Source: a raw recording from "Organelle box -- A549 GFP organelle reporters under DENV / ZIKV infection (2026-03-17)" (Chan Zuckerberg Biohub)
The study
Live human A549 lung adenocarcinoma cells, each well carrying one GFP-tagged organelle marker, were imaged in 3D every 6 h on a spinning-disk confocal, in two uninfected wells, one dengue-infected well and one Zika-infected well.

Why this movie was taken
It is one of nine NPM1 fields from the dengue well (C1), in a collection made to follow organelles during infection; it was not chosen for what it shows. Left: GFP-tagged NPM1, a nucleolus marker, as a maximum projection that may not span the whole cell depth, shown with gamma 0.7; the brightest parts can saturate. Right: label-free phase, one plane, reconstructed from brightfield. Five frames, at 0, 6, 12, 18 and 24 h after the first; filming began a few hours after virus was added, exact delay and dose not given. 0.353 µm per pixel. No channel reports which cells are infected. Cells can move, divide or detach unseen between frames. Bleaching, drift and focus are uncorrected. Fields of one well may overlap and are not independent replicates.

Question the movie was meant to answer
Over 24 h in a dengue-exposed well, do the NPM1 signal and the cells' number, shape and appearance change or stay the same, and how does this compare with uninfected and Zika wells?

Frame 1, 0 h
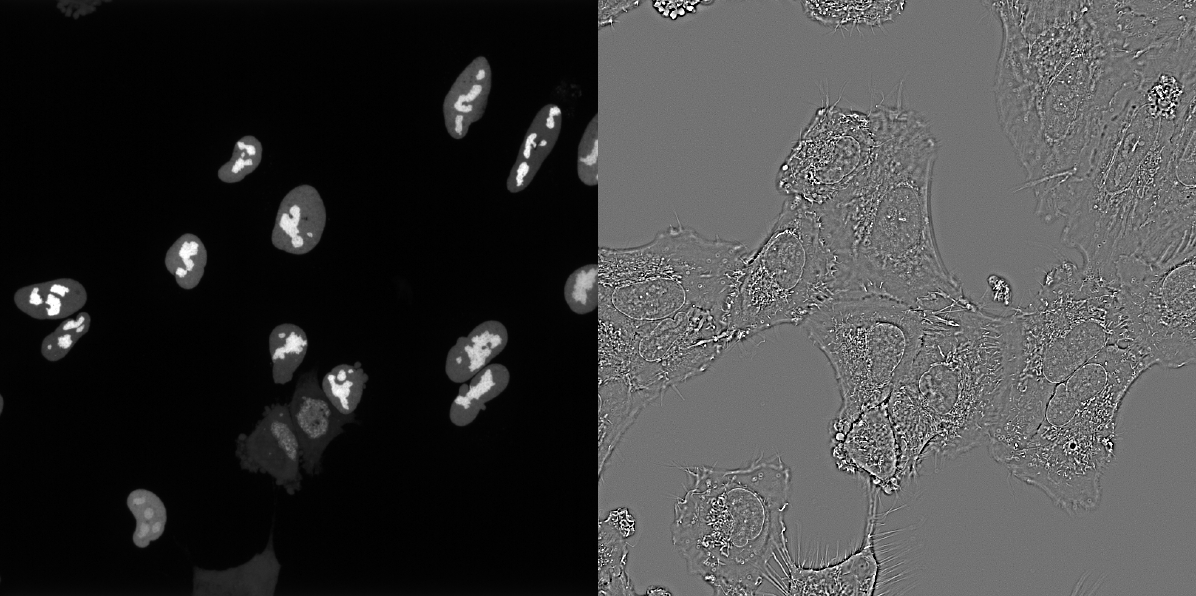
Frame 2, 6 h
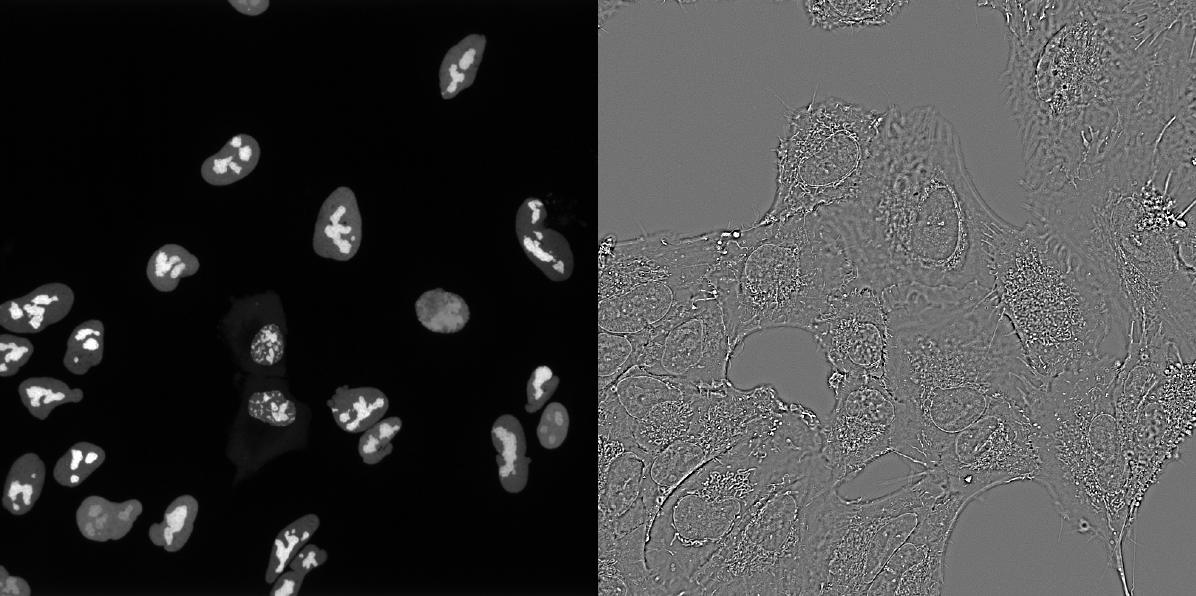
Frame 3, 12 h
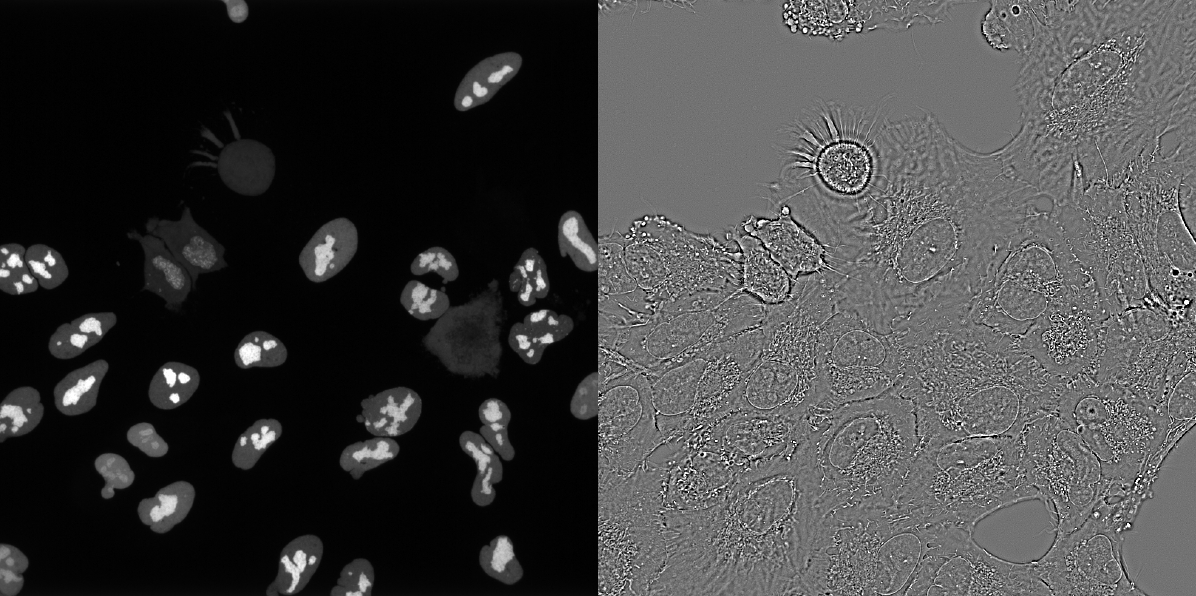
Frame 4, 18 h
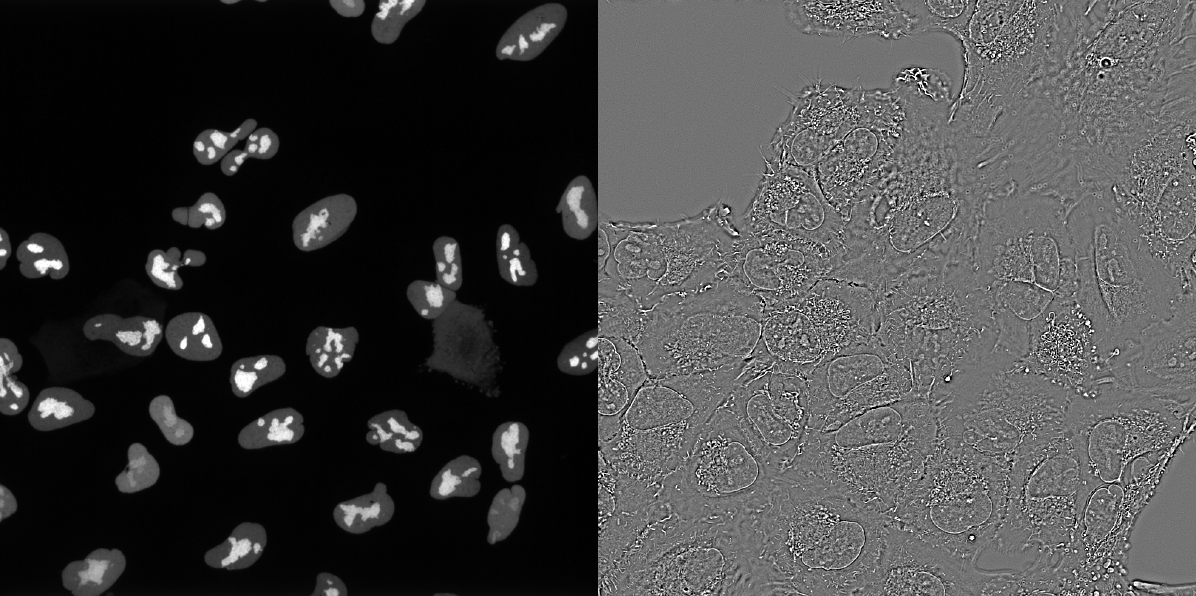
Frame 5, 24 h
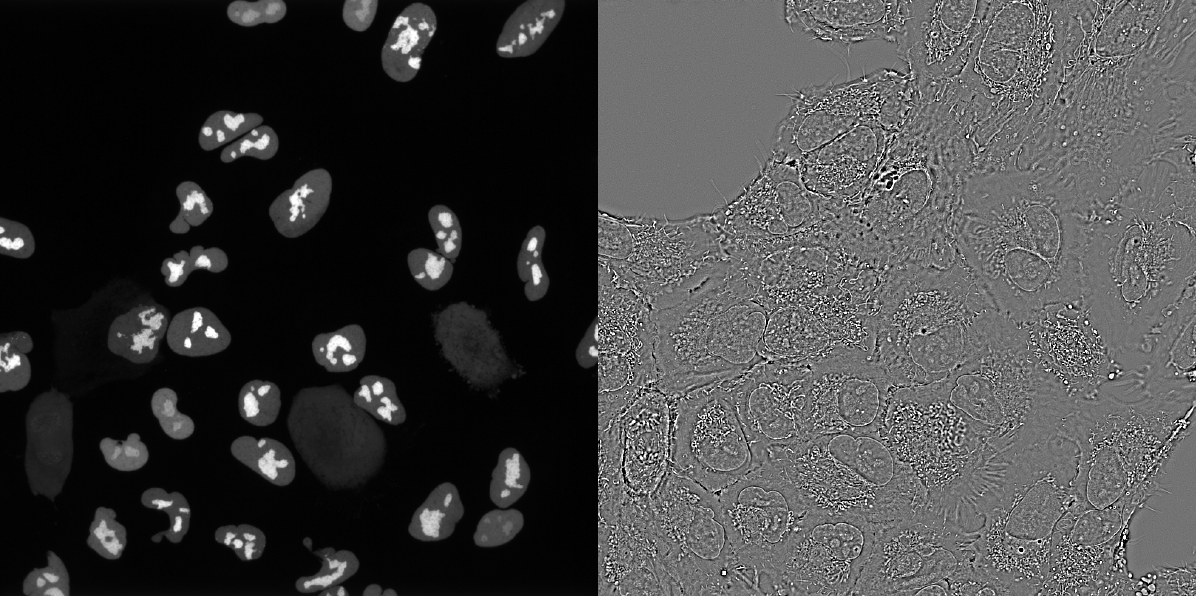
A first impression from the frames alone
A spread cell loses its nucleoli and nucleus-cytoplasm NPM1 boundary for at least 12 h without rounding, dividing or lysing. Seen: NPM1 is diffuse through a ragged-edged, attached, granular cell at 12, 18 and 24 h, with no nucleus, nucleolus or chromosome-like pattern. Established: mitosis usually lasts about an hour, and NPM1 coats mitotic chromosomes. Inference: a simple nuclear-envelope leak should let NPM1 out but leave nucleoli, as in the leaky cell elsewhere in this field. Losing both points to a mitosis-like arrested state or to slow death with nucleolar dissolution. It may descend from the mottled nucleus seen nearby at 6 h, but tracking is ambiguous.

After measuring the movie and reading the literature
Flat cell without nucleoli persists twelve hours
In a dengue-exposed well, one attached lung cancer cell shows a nucleolus protein spread through its whole body, with no visible nucleolus and a dim spot at its centre, in three pictures taken over 12 hours, so it is either stuck in something like cell division or dying slowly, and these images cannot say which.

What could not be tested comes first: these movies have no DNA, lamin, mitotic, death or viral marker, no z-stack, and 6 h gaps. Mechanism and cause are therefore inference.

NPM1 normally marks nucleoli inside a bright nucleus. One attached cell at right-centre breaks that pattern at 12, 18 and 24 h: NPM1 fills the cell and no nucleolus is seen. The count is one cell over 12 h. Its centroid moves about 11 and 7 px, its area is 622/565/576 um2 and its mean signal 61/61/63. No pair among 66 unrelated diffuse pairs matches as closely in area and mean (limits chosen afterwards). Three separate short mitoses are thus unlikely.

The cell is not patternless, as first described. A central NPM1-poor body persists: 0.53/0.58/0.71 of the surrounding signal, against 0.84-1.23 in 10 other diffuse objects. It may be chromatin, in a mitotic mass or in a condensed nucleus. A darkest-patch version of the measure overlaps with the others (0.51-0.91), and a projection that misses some depth could deepen the dip, though it would not explain NPM1 throughout the cell.

I lean to a stalled mitosis-like state (45%) over slow non-lytic death (38%); the two may be one sequence. For mitosis, NPM1 leaves nucleoli in open mitosis, and no chromosome coat is visible even in the other diffuse cells here, so its absence does not count against it, although NPM1 is known to join the chromosome periphery. Against it, the cell does not round, and its deep centre differs from the presumed mitotic cells. Against death, brightness and area stay steady and there is no blebbing. Simple leakage fits poorly: the leaky cell in this field keeps nucleoli.

DENV_6, same well, has one similar cell at 18 and 24 h, dip 0.60/0.69. It is dimmer (39/40), its texture is ordinary (0.087/0.085, focal 0.125-0.130), and it covers only 6 h. Edge roughness does not separate either cell from others. No clear persistent case appears in DENV_5, ZIKV_8 or two uninfected fields, but an edge-cut ZIKV_8 candidate stays open, and diffuse cells first seen at 24 h cannot be called transient. Dengue is not implicated.

The record has no paper. The nearest paper opened reports Zika-induced mitotic catastrophe in neural progenitors; what remains new is this single unmarked cell. Frequent imaging with DNA and lamin markers, then mitotic, caspase and dengue staining counted blind across wells, would decide.

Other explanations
1. Slow non-lytic death, with nucleoli dissolved and a condensed or shrunken NPM1-poor nucleus: about 38%. For: deep central dip, ragged beaded edge and coarse phase granules. Against: stable area and mean for 12 h, no blebbing as in the ZIKV_8 cells; no death marker. It may follow or overlap mitotic arrest.
2. Interphase nuclear rupture, nucleolar stress or NPM1 export from an intact nucleus: about 10%. For: ZIKV_8 at 24 h has a diffuse cell with a dark oval that looks like an outlined nucleus (darkest patch 0.51). Against: that cell and the leaky cell in the main field keep bright spots or nucleoli; the focal cell does not.
3. Different brief mitoses at the same place: about 4%. Against: position, area and mean match; 0 of 66 unrelated pairs match as well. For: 6 h gaps, no continuous tracking.
4. Projection or focus hiding a nucleus: about 3%. A projection missing part of the depth could drop a nucleus and could deepen the central dip. Against: neighbours in the same frames show sharp nuclei, three frames agree, and whole-cell NPM1 would remain unexplained. The z-stack was not available.

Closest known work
Nearest opened: PMC9093132, Zika triggers unscheduled mitotic entry and mitotic catastrophe in neural progenitors. Same: flavivirus, abnormal mitosis and death. Differs: Zika, other cells, multilobed or micronucleated nuclei; the passages read show no 12 h flat diffuse-NPM1 cell. What is left as new is one unmarked A549 cell in that state in a dengue-exposed well.
PMC5180086 (opened): live imaging of abnormal mitoses in Zika-infected progenitors, counted against mock. Different virus, cells and marker.
PMC4032110 (opened): NPM1/B23 belongs to the perichromosomal layer; live GFP-B23 divisions in HeLa. No virus or 12 h flat state in the passages read.
PMC3814971 (opened): parvoviruses cause mitosis-like nuclear envelope breakdown. DNA virus; no NPM1 result in the passages read.
PMC9640912 (opened): live dengue ER reporter; passages read concern ER, not nucleoli.
PMC11312075 (opened): review; stress releases NPM1 from nucleoli, T234/T237 phosphorylation aids mitosis and detachment.
PMC5778756 (abstract only): human flat mitotic cells.
PMC7575006 (abstract only): circovirus moves NPM1 to nucleoplasm and cytoplasm.

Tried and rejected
Drift, saturation, repeated frames: neighbours move and change while the object holds. Nearest-neighbour tracking back to 6 h: rejected, median nuclear displacement is 28-33 px. Summed NPM1 before and after (474 at 6 h, 275-302 later): not used, a maximum projection does not conserve signal. Texture and edge roughness as class markers: rejected, DENV_6 texture is ordinary and roughness overlaps. Darkest-patch dip: biased by choosing the minimum and overlapping, so remeasured at the centroid. ZIKV_8 diffuse cells at (410,56) 6 h and (207,149) 12 h as one cell: rejected, about 220 px apart. ZIKV_8 bottom-edge cells at 12 and 18 h, about 50 px apart: left open, both cut by the edge. The round 12 h cell is gone at 18 h and a nuclear pair is nearby, but this was not tracked, so it is not used as proof of mitosis. The diffuse-cell detector also picks up rims and haze, so it gives no rate. Searches ran out, so absence in print is weakly tested.

